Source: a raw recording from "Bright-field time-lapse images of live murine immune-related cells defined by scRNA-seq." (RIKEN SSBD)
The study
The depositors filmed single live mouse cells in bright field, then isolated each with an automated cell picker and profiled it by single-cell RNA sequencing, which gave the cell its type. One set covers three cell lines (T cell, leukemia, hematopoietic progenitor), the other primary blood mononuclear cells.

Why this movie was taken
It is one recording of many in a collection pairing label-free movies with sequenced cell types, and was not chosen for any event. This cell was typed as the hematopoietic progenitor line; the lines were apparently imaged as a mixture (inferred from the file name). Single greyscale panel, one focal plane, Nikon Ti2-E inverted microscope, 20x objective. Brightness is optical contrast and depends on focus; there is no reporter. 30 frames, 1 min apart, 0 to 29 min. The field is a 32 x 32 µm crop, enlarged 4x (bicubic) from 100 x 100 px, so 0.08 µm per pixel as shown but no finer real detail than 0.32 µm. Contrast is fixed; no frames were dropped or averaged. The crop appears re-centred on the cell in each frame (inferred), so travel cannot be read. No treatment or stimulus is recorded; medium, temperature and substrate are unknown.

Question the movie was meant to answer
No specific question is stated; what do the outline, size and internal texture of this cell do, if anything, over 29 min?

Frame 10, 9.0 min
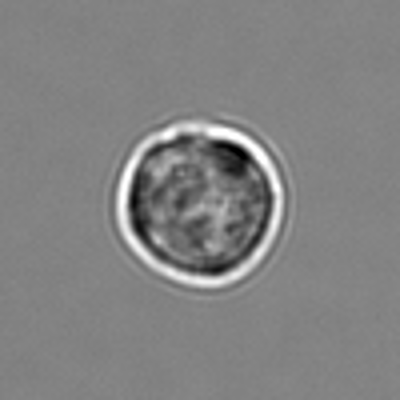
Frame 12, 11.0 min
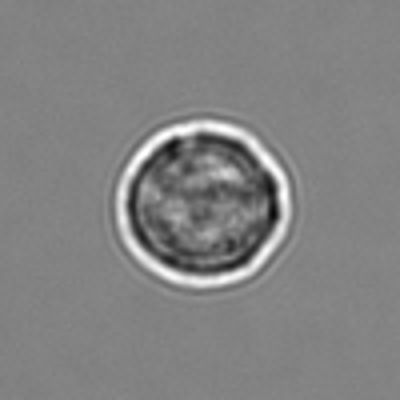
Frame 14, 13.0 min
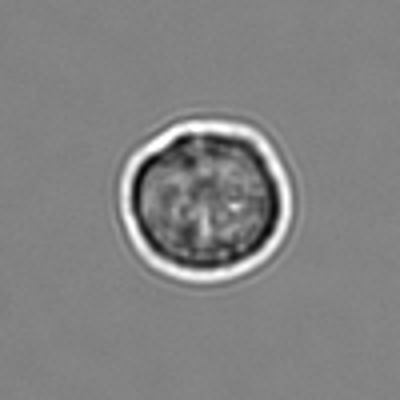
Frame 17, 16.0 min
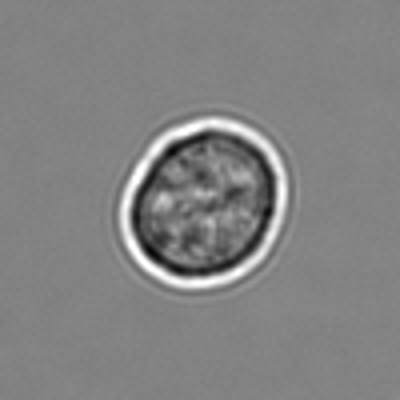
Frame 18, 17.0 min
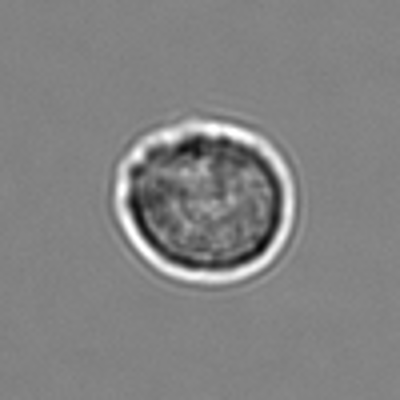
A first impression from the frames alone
Cortical activity is scattered early, then stays mostly in one sector fixed relative to the field. Seen: in the first 9 min strong deformations occur all round the cell (left at 0 min, lower right at 3-4 min, right at 7 min, left and lower right together at 8 min). From 9 min on, nearly every notch, step, knot, scallop, dent or faint bulge lies in one sector (9, 11-15, 17-23, 25-29 min). The opposite flank stays mostly smooth, with the 11 min lobe as the main exception. The notes suspect recurring weak cortex between pairs of frames but do not describe this change over the whole movie. Inference: a resting progenitor may have polarised its cortex without stimulus, or an outside cue may set the active side, such as a neighbour beyond the crop, an attachment point, flow or a tilted substrate. Established: in other suspended blood cells, blebbing or ruffling can concentrate at one pole. One cell and a by-eye count are weak evidence.

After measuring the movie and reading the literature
A resting progenitor's surface activity favours one side
In one film of a round blood progenitor cell, about 17 of the last 21 frames show surface dents and bulges leaning to the upper or upper-left side, while the first 9 frames show no preferred side; none of three other round cells repeated this sequence, and its cause is untested.

What is missing comes first. Whether the active side is fixed to the dish or to the cell could not be tested, because internal texture changes too fast to follow rotation (11 of 29 frame pairs usable). The cause is untested: there is no cortical marker and no uncropped field. And the sequence appeared in 0 of 3 other cells where it could be tested.

Seen. This round progenitor (mean contour radius 5.8 um) keeps denting, notching and bulging at its edge. In frames 10-30 the deviations lean to the top and upper left in 17 of 21 frames by leave-one-out (R=0.26 at 104 deg; p=0.0002, or 0.003 with three-frame blocks). A second outline and the rim texture agree, and dropping the two largest events leaves it. Frames 1-9 show no preferred side (p=0.88), which fewer frames do not explain. The change itself passes an any-onset scan for the contour (p=0.03-0.05) and at native pixels (0.01-0.03).

Seen, against. The outer outline does not confirm the change in its equal-weight form (p=0.10 and 0.16), and the best onset moves from frame 8 to 20. Only frames 17-23 are significant alone by outline. The largest deviation lies in the sector in 14 of 21 frames, and edge displacement is borderline. So activity leans to one side; it is not confined there, and no onset minute is secure.

Artefacts. The enlargement did not create it. Halo brightness varies with angle, and a T cell's rim measure weakly points the same way, but early frames share the optics, and removing the fixed pattern changes nothing. Re-centring hides travel; the crop hides neighbours.

Other cells. One round progenitor was one-sided early, near 95 deg, and lost it; another leaned weakly near 190 deg with poor edge contrast. A T cell that looks right-sided gave no significant result, so nulls are weak. A fourth progenitor is overtly polarised.

Inference. Weak, drifting, cell-intrinsic polarity is my best reading (about 50%); an outside cue is about 25%.

Prior work. The record has no such analysis and no source paper was found. Cultured human progenitors polarise (PMC2794375), some leukaemic lymphocytes do so spontaneously (PMC7010256), and zebrafish progenitors turn random blebbing into polarity in uniform LPA (PMC4328143). What is left is a one-cell, timed record of a lean before any visible shape polarity.

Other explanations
1. External cue or constraint (attachment, neighbour outside the crop, flow, tilt): about 25%. For: a field-fixed sector would follow; plate13_32 early also favours about 95 deg. Against: no neighbour or debris in the 32 um crop; plate16_13 favours about 190 deg. Decisive test (uncropped well, other cells of the same well) cannot be run.
2. Chance runs plus a post hoc boundary: about 15%. For: outer-outline onset scan p=0.16; 0 of 3 repeats; plate16_13 reaches a similar best-window p (0.019 versus 0.017 here). Against: contour onset scan p=0.013-0.047, late block-3 p=0.003.
3. Optics or tracking: about 10%. For: halo varies with angle (230-252 grey levels); the rim measure in the T cell also points near 100 deg, though weakly (R=0.08, p=0.01, block-3 p=0.04). Against: early frames share the optics and show no bias; removing the fixed rim pattern leaves R=0.26-0.29, p<=0.001 for blocks 1-3; native pixels agree; notches are visible.
4. A cortical patch carried by a rotating cell: not separable. Cell-frame correction gives slightly lower concentration (outline 0.34 vs 0.36, rim 0.23 vs 0.30), with unreliable rotations.

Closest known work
Nearest opened: PMC2794375: cultured human CD34+ progenitors polarise with a leading edge and uropod; flotillins are asymmetric in some unstimulated round blood cells. Same: haematopoietic progenitor polarity. Different: human, marker-based, overt shape. Left as new: only a timed angular record of edge activity in one still-round mouse progenitor.
PMC4328143 (opened): zebrafish progenitors in suspension go from random blebbing to stable polarity in uniform LPA through contractility fluctuations. Same: random to one-sided without a gradient. Different: zebrafish, LPA, large stable bleb, myosin imaged.
PMC7010256 (opened): 10-38% of cultured CLL cells polarise spontaneously. Different: overt shape, manual scoring.
PMC5532237 (abstract only): Dictyostelium blebs favour concave regions; possible local recurrence rule, untested here.
PMC7588466 (abstract only): E-cadherin focuses blebs at the front of zebrafish germ cells.

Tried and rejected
Cell-frame rotation correction: texture matching too weak to decide. First outlines of the other movies followed outer diffraction rings or failed; the dark-rim-to-halo contour replaced them but still errs in a few frames (plate13_32 frame 29, excluded). With the rejected outlines some other cells did look clustered (for example plate13_32 late, R=0.19 at about 291 deg, p=0.02, block-3 p=0.09). Processing as a cause: the 4x enlargement was tested by returning to 100 px (contours correlate 0.95, same result). No averaging was done. Repeated frames not seen (consecutive differences 5.3-9.2 grey levels). Re-centring cannot create the bias directly, because I re-centre every contour and drop modes 0-2, but it hides travel; cropping hides neighbours. Strong-event counts are descriptive: sector chosen post hoc.

